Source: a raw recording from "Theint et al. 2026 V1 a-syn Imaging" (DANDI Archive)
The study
Lewy body dementias involve alpha-synuclein aggregates in cortical neurons and impaired visual perception. The authors inject primary visual cortex (V1) of Thy1-jRGECO1a mice with alpha-synuclein pre-formed fibrils, which seed aggregates, or a control solution. They image awake mice through a cranial window over the following months to ask how pathology affects spontaneous and visually evoked activity.

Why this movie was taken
It is one of many recordings, not chosen for what it shows. It is a two-photon recording of upper-layer V1 in an awake, head-fixed mouse 6 months after injection; which injection is not stated. jRGECO1a brightens when neurons and their processes fire; it does not report aggregates. Left: fluorescence. Right: dF/F of the same field against each pixel's 30th percentile, 0% black to +79% white; faint flickering grain is photon noise. Pixels 1.1 µm; 150 frames over 59.6 s, each averaging 4 raw frames taken at 10 Hz, so brief events are blurred. By protocol, gratings in one of 8 directions were shown to the opposite eye for 1 s, with 3 s of gray between; onsets and directions are not in the file. Frames are rigidly aligned; motion in depth remains and bleaching is uncorrected.

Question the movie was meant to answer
Which cells, if any, change fluorescence while gratings are shown, when, and by how much?

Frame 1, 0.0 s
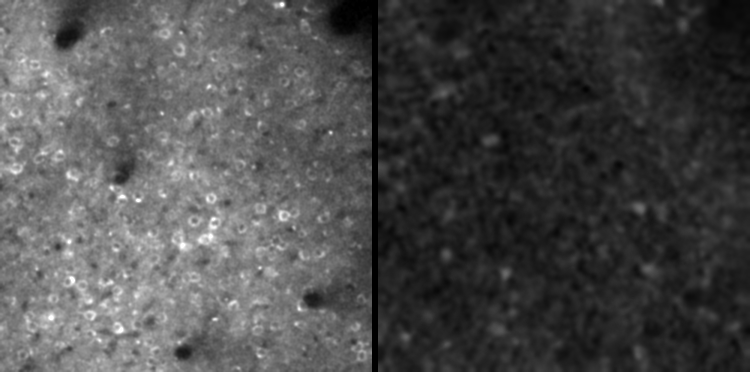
Upper-layer V1 is a sheet of excitatory pyramidal neurons, here expressing jRGECO1a under Thy1, embedded in a mesh of their own dendrites and of local and long-range axons. The somata appear as rings because the sensor fills the cytoplasm but is largely kept out of the nucleus by an export signal, and the glow between them is neuropil. The dark, round gaps are probably blood vessels, which carry no sensor. When a neuron spikes, voltage-gated channels admit calcium, which binds jRGECO1a and brightens it. In V1 of anesthetized Thy1-jRGECO1a mice the signal halves in about 110 to 180 ms after a grating response (PMC6181368), so here one frame is long enough for most of a brief burst to clear. In healthy mouse V1, many of these cells prefer particular grating orientations or directions, so each grating should recruit a sparse, scattered subset. The experiment asks whether such recruitment persists six months after injection; neither aggregates nor the injection type can be read from this signal.

At this moment few somata stand out, and the raised signal is diffuse: the neuropil sits about 11% above its own baseline, possibly from shared input to axons and dendrites, although uncorrected bleaching would also make the first frame bright. A few soma-sized spots reach about 30%, including one in the close-up. These are probably weakly active cells or calcium decaying from earlier firing. One frame cannot tie them to a grating, and bright resting rings may simply reflect higher sensor expression.

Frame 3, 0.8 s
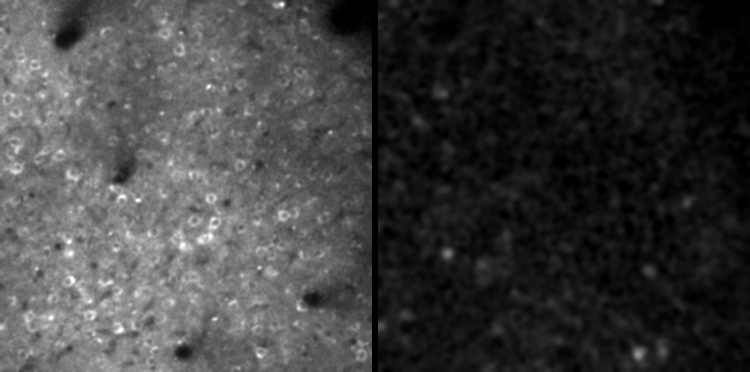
A few neurons fire while the surrounding network settles, a sparse pattern with no field-wide recruitment. Between the two lower vessels, a soma-sized spot brightens by 0.4 s and is still raised, at about 40%, at 0.8 s, when an adjacent spot is also up. Since this sensor loses most of a brief transient within one frame, the first cell probably fired again; the nearby spot could be a co-active neighbour or a process of the same cell. Another soma, farther toward the opposite side of the field, is also clearer at 0.8 s. Meanwhile, the brightest spot of the opening frame, right of centre, has faded, fitting calcium clearance after earlier firing.

The neuropil's diffuse dF/F halves, from about 11% to 5%, as shared axonal and dendritic activity probably wanes. The pattern of resting rings changes no more than between ordinary frames, so a large depth shift is an unlikely cause of this fall. Nothing here yet identifies a grating response; spontaneous firing would look the same.

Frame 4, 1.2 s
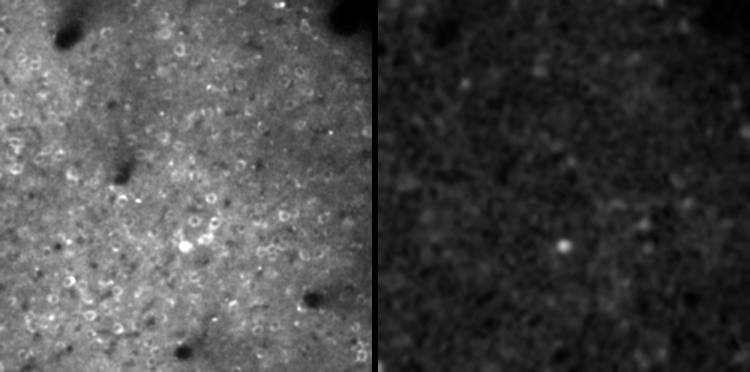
One neuron in the central cluster now fires strongly, probably a burst of several spikes. Calcium lifts its jRGECO1a signal from near baseline to roughly 60% dF/F within one averaged frame, and its soma becomes a compact, bright disk. The rings beside it stay nearly unchanged, so tissue motion alone is an unlikely cause. The filled centre may mean that the plane cuts the cell's edge, or that out-of-focus light hides its nucleus.

Elsewhere, the pair between the lower vessels and the soma toward the opposite side fade, consistent with calcium clearance, while one spot near the vessel-free right side persists weakly. Neuropil dF/F climbs back across the field to roughly 9%, almost its opening level, so shared activity fluctuates rather than simply waning. Renewed common input could produce that rise, and the ring pattern as a whole stays stable, giving little sign of depth motion. One strongly active cell fits either a selective grating response or spontaneous firing; only repeated, stimulus-locked responses would distinguish them.

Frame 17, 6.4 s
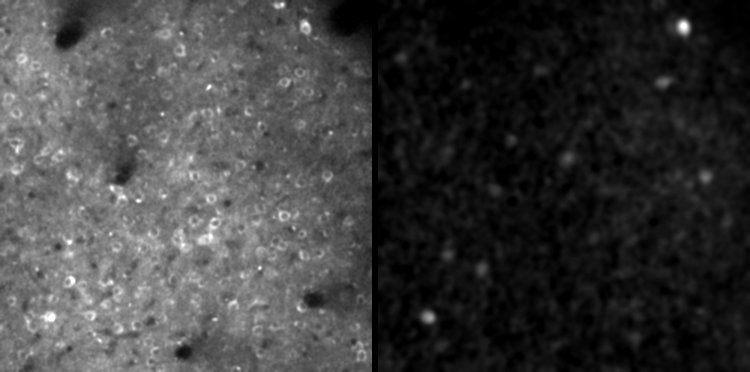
Neurons fire in brief, shifting subsets, with no field-wide event. The central cell climbs further, to the top of the dF/F scale at 1.6 s, so its true peak is hidden; by 2.0 s it has dropped to about a third, as expected when a short burst ends. By then another soma right of centre saturates, with weak diffuse neuropil brightening above it, perhaps local shared input. It is near baseline at 2.8 s. A cell beside the large corner vessel fires strongly at 2.4 and 2.8 s, and weaker somata follow, including an adjacent pair just above the centre at 4.8 s.

Two cells then return almost exactly one stimulus cycle later. The corner-vessel cell jumps again at 6.4 s, 4.0 s after its first onset, and a lower-left soma raised at 2.0 s returns at 6.0 s, also 4.0 s later, and is fading by 6.4 s. Both intervals match the 4-s grating spacing, but one repeat each cannot establish locking. The smeared tissue at 5.6 s suggests that the animal moved, and ring patterns differ most around then, so motion may touch the second responses. The corner-vessel cell's first response came with stable rings and is safer evidence of firing.

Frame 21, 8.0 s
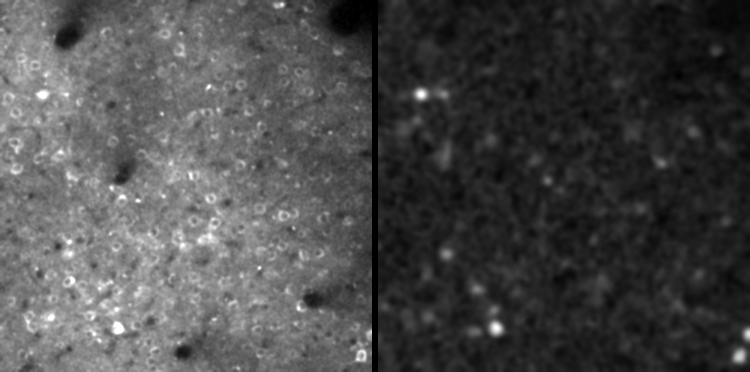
Activity first thins to a near-quiet network, then a broader set of neurons fires together. The corner-vessel and lower-left cells lose most of their calcium signal by 6.8 s, consistent with brief bursts ending, while a soma beside the corner-vessel cell is also raised. By 7.2 s an upper-left neuron reaches the top of the dF/F scale. A lower-right soma also brightens and stays at 60% or more through 8.0 s, which suggests continued or repeated firing.

At 7.6 s the neuropil is dim and few cells are raised. At 8.0 s the upper-left cell is bright again after falling to about 30%, which is probably a second burst. It is joined by a strong lower soma, a second lower-right cell and several weaker spots, while neuropil dF/F rises across the field to about 10%. Shared input to axons and dendrites could produce this pattern, whether from a grating or from a change in the animal's state. The ring pattern changes no more than usual across this step, so a depth shift explains little of it.

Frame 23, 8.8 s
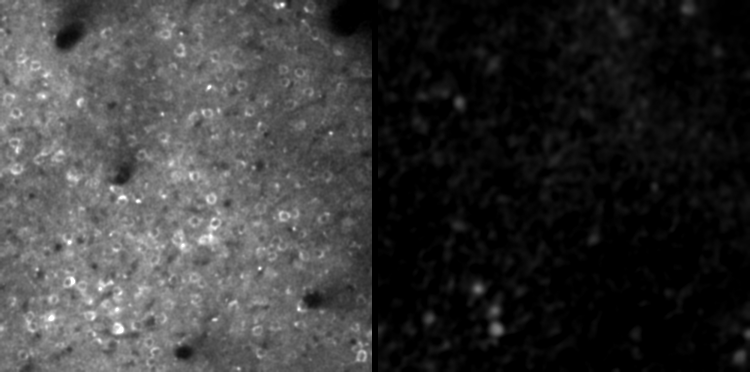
The broad activity seen at 8.0 s winds down, with cells dropping out at different times. The upper-left neuron loses most of its jRGECO1a signal by 8.4 s, while the weaker spot beside it persists briefly. The lower-right pair stays strong until 8.4 s and is much dimmer by 8.8 s. One of these cells has been raised since 7.2 s, which suggests sustained firing for about a second or more; that would suit a 1-s grating, but also spontaneous activity. A lower-left group fades more slowly: its brightest soma dims from about 75% to 58% and then 36%, with two or three weaker neighbours still raised. Calcium from a single burst would probably leave this sensor faster than that, so the cell likely keeps firing at a declining rate.

Neuropil dF/F falls at each step to about 2% by 8.8 s, while the ring pattern stays stable. Shared axonal and dendritic input is therefore the likelier thing to wane, rather than tissue moving out of the plane. A ring emerges near the upper-left cell at 8.8 s along with a modest dF/F spot, so either weak firing or slight motion into the plane could explain it.

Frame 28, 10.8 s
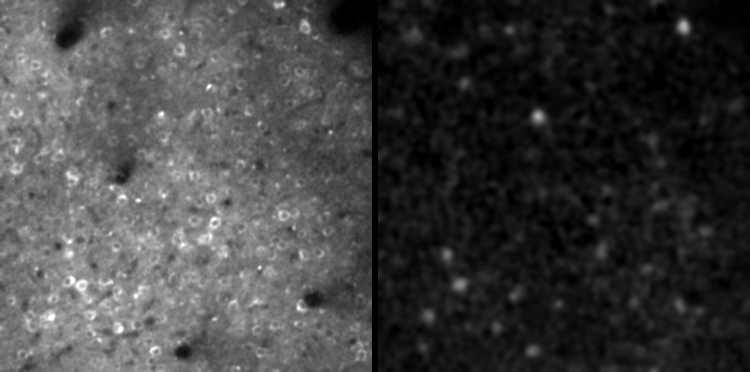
The network passes activity between a few neurons at a time, without another broad event like that at 8.0 s. The brightest lower-left soma fades over about 1.5 s, longer than calcium clearance after one short burst would probably take, so some firing may have continued. A neighbour that persists as this soma fades is raised again at 10.4 s.

Two spots above centre rise together at 10.0 s; only the upper one recovers, brightening further by 10.8 s, which suggests a second burst. A central-cluster neuron flares at 10.4 s and is a faint remnant one frame later.

At 10.8 s the corner-vessel cell, apparently the same one, brightens a third time. Its peaks at 2.8, 6.4 and 10.8 s average the 4-s stimulus spacing, so a grating response is more plausible, though unproven without onsets. Neuropil is not darker this time, which weakens a depth-shift explanation, but other resting rings still change.

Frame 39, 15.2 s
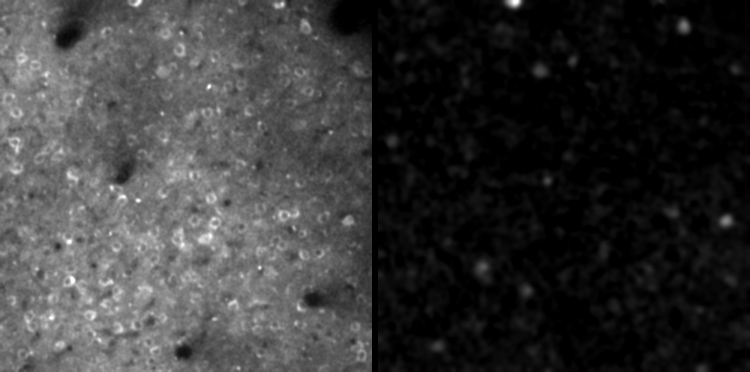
A few neurons fire in brief, local bursts, and one of them fires twice. The corner-vessel cell peaks at 11.2 s. Below it, a soma reaches the top of the dF/F scale at 11.6 s while its neighbour rises to about 40%. It drops close to baseline by 12.4 s, is slightly raised at 12.8 s, and saturates again at 13.6 s. Its ring remains visible when it is dim, so real calcium entry is more likely than motion. Peaks about 2 s apart cannot both fall within 1-s gratings spaced by 3 s of gray, so at least one was probably spontaneous or an after-response.

At 13.6 s a nearby weaker cell also shows thin branches, probably dendrites carrying calcium. A right-edge cell then flares to about 75% for one frame at 14.0 s, and several scattered somata rise weakly at 14.4 s.

From 14.8 s a cell at the tissue's upper edge is bright and the corner-vessel cell returns at about 35%, in the same place as before. Its four onsets, at 2.4, 6.4, 10.8 and 14.8 s, are 4.0 to 4.4 s apart, which suits a grating response, though onsets of the gratings are unknown. The ring pattern changes little at 15.2 s, so a depth shift is a weak alternative.

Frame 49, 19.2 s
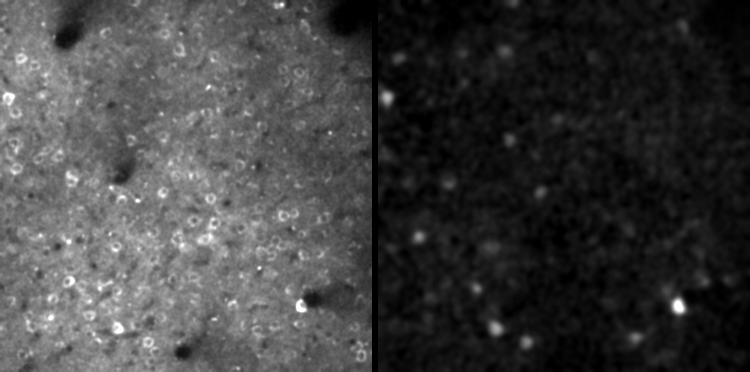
A set of widely separated neurons fires together again, the network falls nearly silent, then a wider group is recruited. At 15.6 s the upper-left neuron that fired at 7.2 and 8.0 s saturates, with faint processes on both sides that are probably dendrites. The lower-right corner cell and the brightest lower-left cell fire with it, as they did around 8.0 s. Three distant cells recurring together after about two stimulus cycles suggest shared tuning or shared input more than chance, but two occasions prove little. The corner cell is still bright at 16.4 s, so it probably kept firing, and it is faint by 17.2 s.

From 16.8 to 18.0 s neuropil and nearly all somata lie at or below baseline. The resting rings are unusually stable then, so low shared input explains this better than depth motion.

The lower-left cell saturates at 18.8 s, and the corner-vessel cell rises to nearly 40%, 4.0 s after its last onset, continuing its run of roughly 4-s returns. At 19.2 s neuropil is raised across the field, the soma beside the lower-right vessel saturates and a left-edge cell fires. A grating or a change in the animal's state could explain this recruitment.

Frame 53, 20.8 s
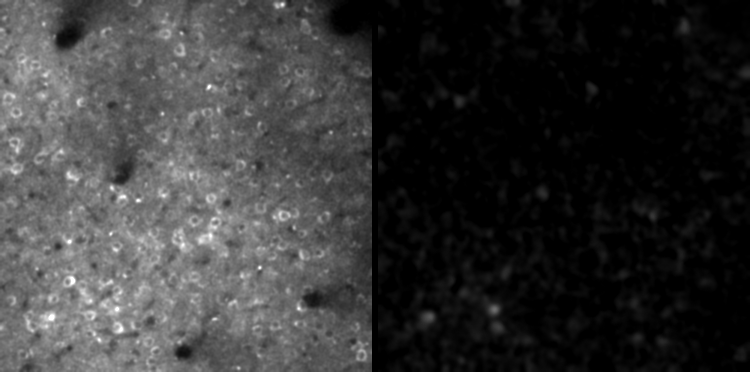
The wider group that fired at 19.2 s now falls quiet, its neurons dropping out at different rates. The soma beside the lower-right vessel loses more than half its signal by 19.6 s and is near baseline by 20.4 s, as expected after one strong burst. The left-edge cell stays bright at 19.6 s, then drops within one frame; its ring remains visible, so calcium clearance is more likely than motion alone. The brightest lower-left cluster cell holds near 50% through 20.0 s, suggesting continued firing. A neighbour just above it rises at 20.0 s and outlasts it, so firing within the cluster is staggered.

The lower-right corner cell, which saturated from 15.6 s, rises modestly at 20.4 s. That interval is near the stimulus cycle, but one weak return cannot show locking.

Neuropil dips at 19.6 s, rises across the field at 20.0 s and is almost entirely dark by 20.8 s. The ring pattern changes little through these reversals, so fluctuating input to axons and dendrites is a better explanation than depth motion. The rise comes about 12 s after that of 8.0 s, or three stimulus cycles.

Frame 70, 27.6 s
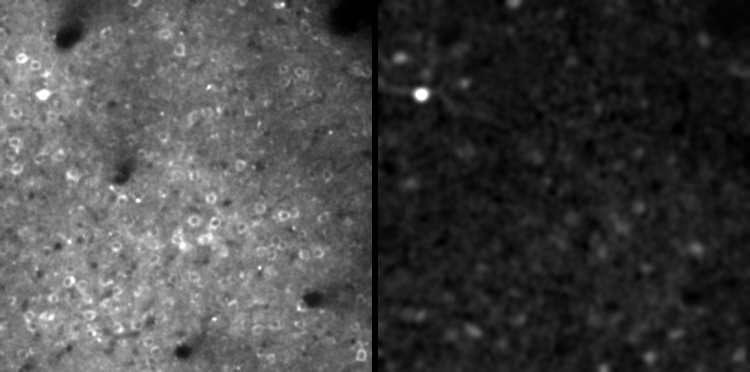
The upper-left neuron that burst around 7.2 to 8.0 s and again at 15.6 s fires a third strong burst at 27.6 s, so calcium floods its soma and spreads into thin processes on both sides. These are probably dendrites invaded by back-propagating spikes. Its onsets are now 8.4 and 12.0 s apart, both close to multiples of the 4-s cycle. A nearby soma rises modestly and neuropil is raised across the field, perhaps through shared input.

Before this, activity was sparse and the tissue unsteady. Frames are repeatedly smeared from 21.6 to 27.2 s, so the animal probably moved on and off for several seconds, and weak spots then are unreliable. The corner-vessel cell is raised from 21.2 to 22.8 s, beginning only 2.4 s after its last onset, which breaks its near 4-s run. A neuron below and right of centre fires strongly at 22.4 s with a scattered group, and again at 26.0 s, 3.6 s later. A soma above centre fires at 23.2 s and is near baseline by 24.0 s. The large burst follows this movement, so arousal or locomotion could drive it as plausibly as a grating.

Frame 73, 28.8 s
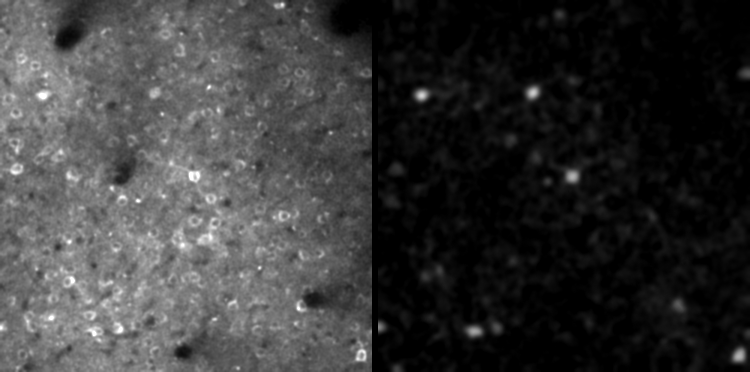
The large burst winds down while other neurons take over in staggered order, so this is sequential recruitment rather than one synchronous event. The upper-left neuron stays saturated through 28.4 s, with a bright stub beside it that is probably a proximal dendrite, and falls to about half the scale or a little more at 28.8 s. It probably kept firing for most of that time, since this sensor clears a brief transient faster, although clipping hides its true peak.

Two edge cells flare at 28.0 s and fade, and a neuron beside the mid-left vessel is moderately raised at 28.0 and 28.4 s. The lower-right corner cell saturates at 28.4 s, following the upper-left neuron by about 0.8 s. These two distant cells were also active together at 7.2 to 8.0 s and at 15.6 s, so this is their third joint event. The intervals are roughly 8 and 12 s, which would suit a shared preferred grating on a 4-s cycle, but shared state or chance remains possible.

At 28.8 s a soma near the centre brightens along with thin processes, so it probably fired. Another above it appears as a filled disk with no clear earlier ring, so depth motion may contribute. Neuropil is now almost entirely at or below baseline.

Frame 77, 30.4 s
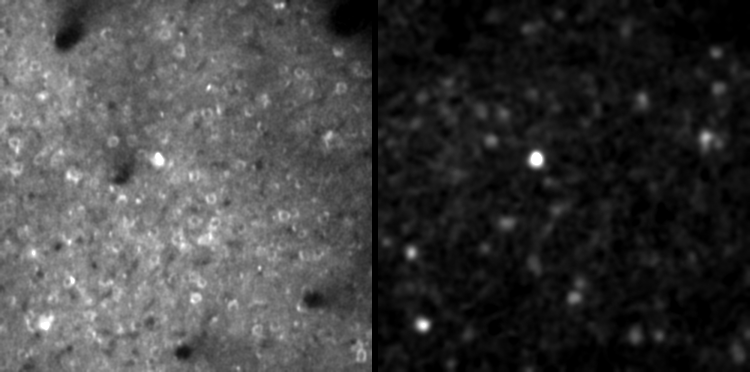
The network passes from a few firing neurons to a broader group, then narrows again. The central soma and the one above it both saturate at 29.2 s. The upper cell's rise and gradual fade, with neuropil dark until 30.0 s, make real firing likelier than my earlier depth-shift suggestion.

As they decline, the neuron beside the mid-left vessel, moderately raised at 28.0 s, builds from about 60% at 29.6 s to saturation at 30.0 and 30.4 s, probably a sustained burst. Scattered somata and neuropil rise with it at 30.0 s, including a soma on the upper right at about 65% and another right of centre at about 60%. The corner-vessel cell itself stays at baseline, about 8 s after its bout near 22 s, so it does not answer every stimulus cycle. A direction-selective cell would not be expected to, so this neither proves nor excludes a grating response. The broad event falls 10.8 s after that of 19.2 s, not a multiple of 4 s, so shared state may matter.

By 30.4 s most of that group has dimmed, while a lower-left cell flares and a right-edge soma rises. Resting rings also change and the frame is slightly smeared, so motion may sharpen some drops, including the upper-left cell's.

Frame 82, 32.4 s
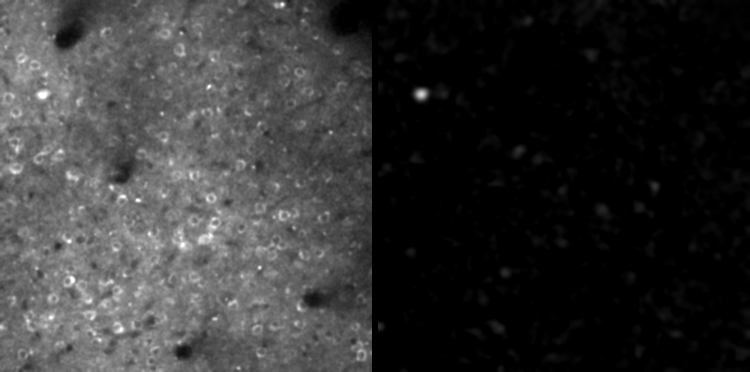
The network narrows to one cell at a time, and the upper-left neuron fires again. The neuron beside the mid-left vessel starts to decline at 30.8 s and is weak by 31.2 s, so its sustained burst has ended and calcium is clearing. A soma below the corner vessel, the one that fired twice at 11.6 and 13.6 s, then saturates for one frame and fades by 32.0 s; its ring persists, which favours a short burst over motion.

At 31.6 s the upper-left neuron brightens along with thin processes on both sides, saturates at 32.0 s and is falling at 32.4 s. Its burst onsets, at 7.2, 15.6, 27.6 and 31.6 s, are 8.4, 12.0 and 4.0 s apart, each within 0.4 s of a multiple of the stimulus cycle. That supports a grating response more than my earlier arousal suggestion. A cell tuned to one axis would skip many cycles, as this one does, but grating onsets remain unknown.

Right-of-centre somata rise at 32.0 s, then nearly everything falls to or below baseline within one frame. Rings change little across that step and keep most of their contrast while the neuropil loses about 9%, so reduced shared input is more plausible than depth motion.

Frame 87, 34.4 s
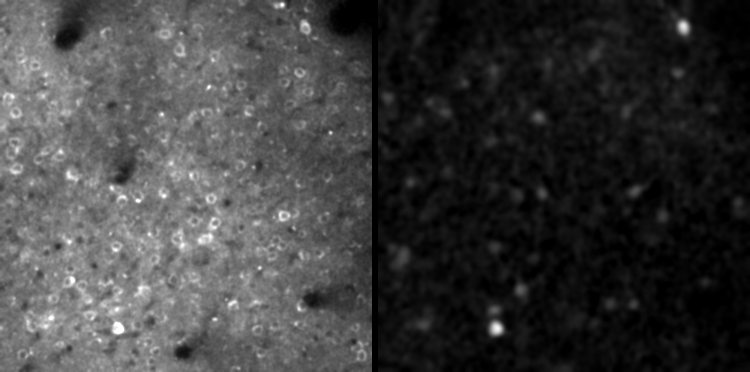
The network goes almost silent, then a few neurons fire strongly against slowly recovering neuropil. The upper-left neuron clears its calcium by 33.6 s. At 33.2 s a left-edge group rises weakly for about one frame, perhaps a few near-synchronous spikes, while neuropil stays at or below baseline.

At 34.0 s the lower-left soma that fired around 8.0, 15.6 and 18.8 s brightens sharply with a weaker neighbour, and it is near the top of the scale at 34.4 s. Its ring was already visible, so calcium entry is more likely than motion. The corner-vessel cell starts weakly at 34.0 s and reaches roughly 65 to 70% at 34.4 s with a thin process, probably a dendrite, which favours real firing although its ring was faint before. Neuropil rises with them, perhaps from shared input.

The corner-vessel cell's active position has not moved since 2.4 s, so one neuron is responsible. Its first five onsets were 4.0 to 4.4 s apart, then it fired early at 21.2 s and was silent around 30 s. The present onset falls back near the original phase of a 4-s cycle. That leaves a grating response possible, but the pattern was noticed after the fact and onsets remain unknown.

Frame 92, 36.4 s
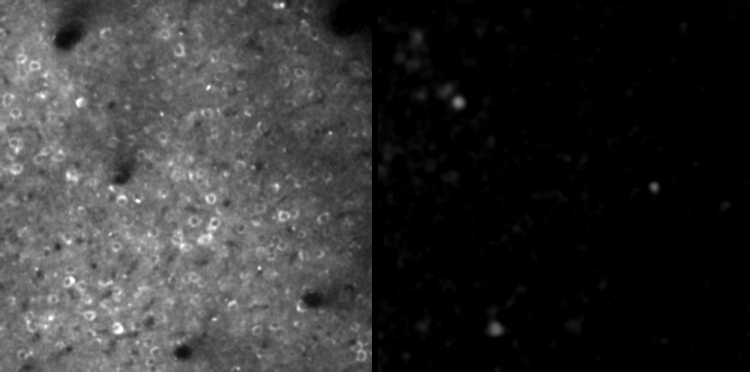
Two neurons keep firing as the wider group falls away. The lower-left cell stays bright from 34.0 to 36.0 s, with a second peak at 35.6 s, then fades by 36.4 s; calcium from one short burst would not last that long with this sensor, so it fired repeatedly. The neighbour that rose with it at 34.4 s stays low during the second peak, so the two cells are not simply sharing one signal. The corner-vessel cell drops to about 15% at 35.2 s, returns to roughly 65 to 70% at 35.6 s and is nearly gone by 36.4 s. Two bursts 1.2 s apart are plausible, perhaps to one grating's onset and offset. Neuropil darkens with the dip but the ring pattern stays stable, so depth motion is an unlikely cause. This second peak departs from the cell's earlier 4-s spacing.

Other cells take brief turns: a left-edge soma rises at 35.2 s, and two adjacent upper-left somata rise at 36.0 s, one strengthening as the other weakens. A small compact spot right of centre, perhaps a soma's edge or a process, also brightens by 36.4 s. Most neuropil is then at or below baseline, so these late rises are not a field-wide brightening.

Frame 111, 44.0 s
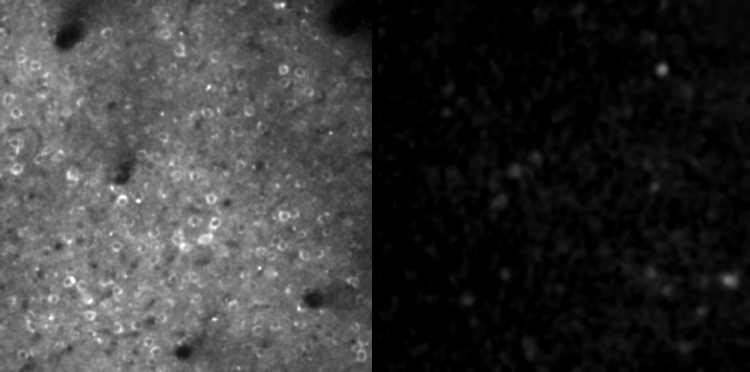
Activity rotates through small, scattered groups of neurons, with no broad synchronous event. The upper-left neuron fires its fifth strong episode, starting at 38.4 s and saturating at 38.8 s, while neuropil is dark, so cell-specific firing is likelier than field-wide input. Its rise begins 6.8 s after its last onset, somewhat early for two stimulus cycles. Two central somata rise moderately with it, one of them probably the cell that burst at 1.6 s. All three are near baseline at 40.0 s. A soma above and right of centre is then bright, followed by separate lower-left cells at 41.6 and 42.8 s and an upper-left soma at 42.0 s. The lower-left cell that was fading at 36.4 s is weakly raised again at 38.8 and 40.0 s, so it probably fired a few more spikes.

Two diffuse patches above centre rise together at 37.6 and 42.8 s, perhaps neuropil or out-of-focus cells sharing input.

The soma below the corner vessel is raised at 37.6 s. Its immediate neighbour saturates at 43.6 s and is clearing at 44.0 s; both lie well below the corner-vessel cell, which stays at or near baseline. A right-edge soma is also active at 44.0 s, with slight neuropil recovery.

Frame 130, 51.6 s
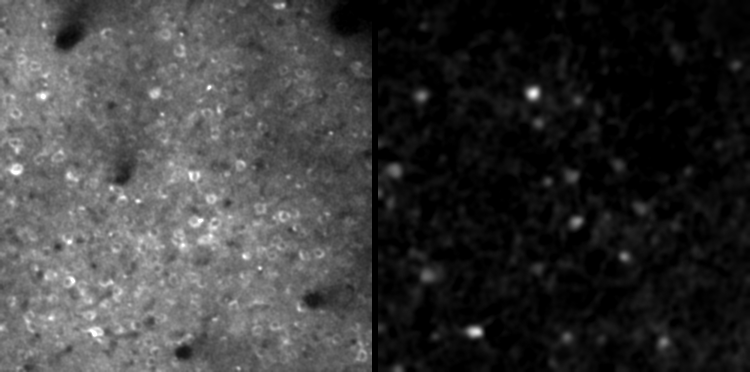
A broad group of neurons fires at 45.2 s, local pairs follow, and two previously active neurons saturate together at 51.2 s. At 45.2 s neuropil rises across the field, probably through shared input, and three cells fire: the corner-vessel cell, the soma well below it and, at about 50%, the right-edge soma. The ring pattern also changes more than usual then, so motion may contribute.

At 46.4 s an upper pair and a left-edge cell are bright while neuropil is dark, favouring cell-specific firing. Another pair above centre fires at 47.6 s, one cell saturating. Activity then thins, leaving one upper-left soma at about 60% at 48.4 s. The right-edge soma is weakly raised again at 49.2 s, 4 s after its peak, which fits the stimulus cycle but is one repeat.

From 50.8 s the upper-left neuron rises, saturating at 51.2 s in its sixth strong episode, together with the lower cell of the upper pair. Those two also fired in close sequence at 28.8 to 29.2 s, so they may share input. By 51.6 s the upper-left neuron has mostly cleared, its partner is still bright, and a lower-left soma saturates with several moderate neighbours. A grating or arousal could recruit them; rings change, so depth motion may contribute.

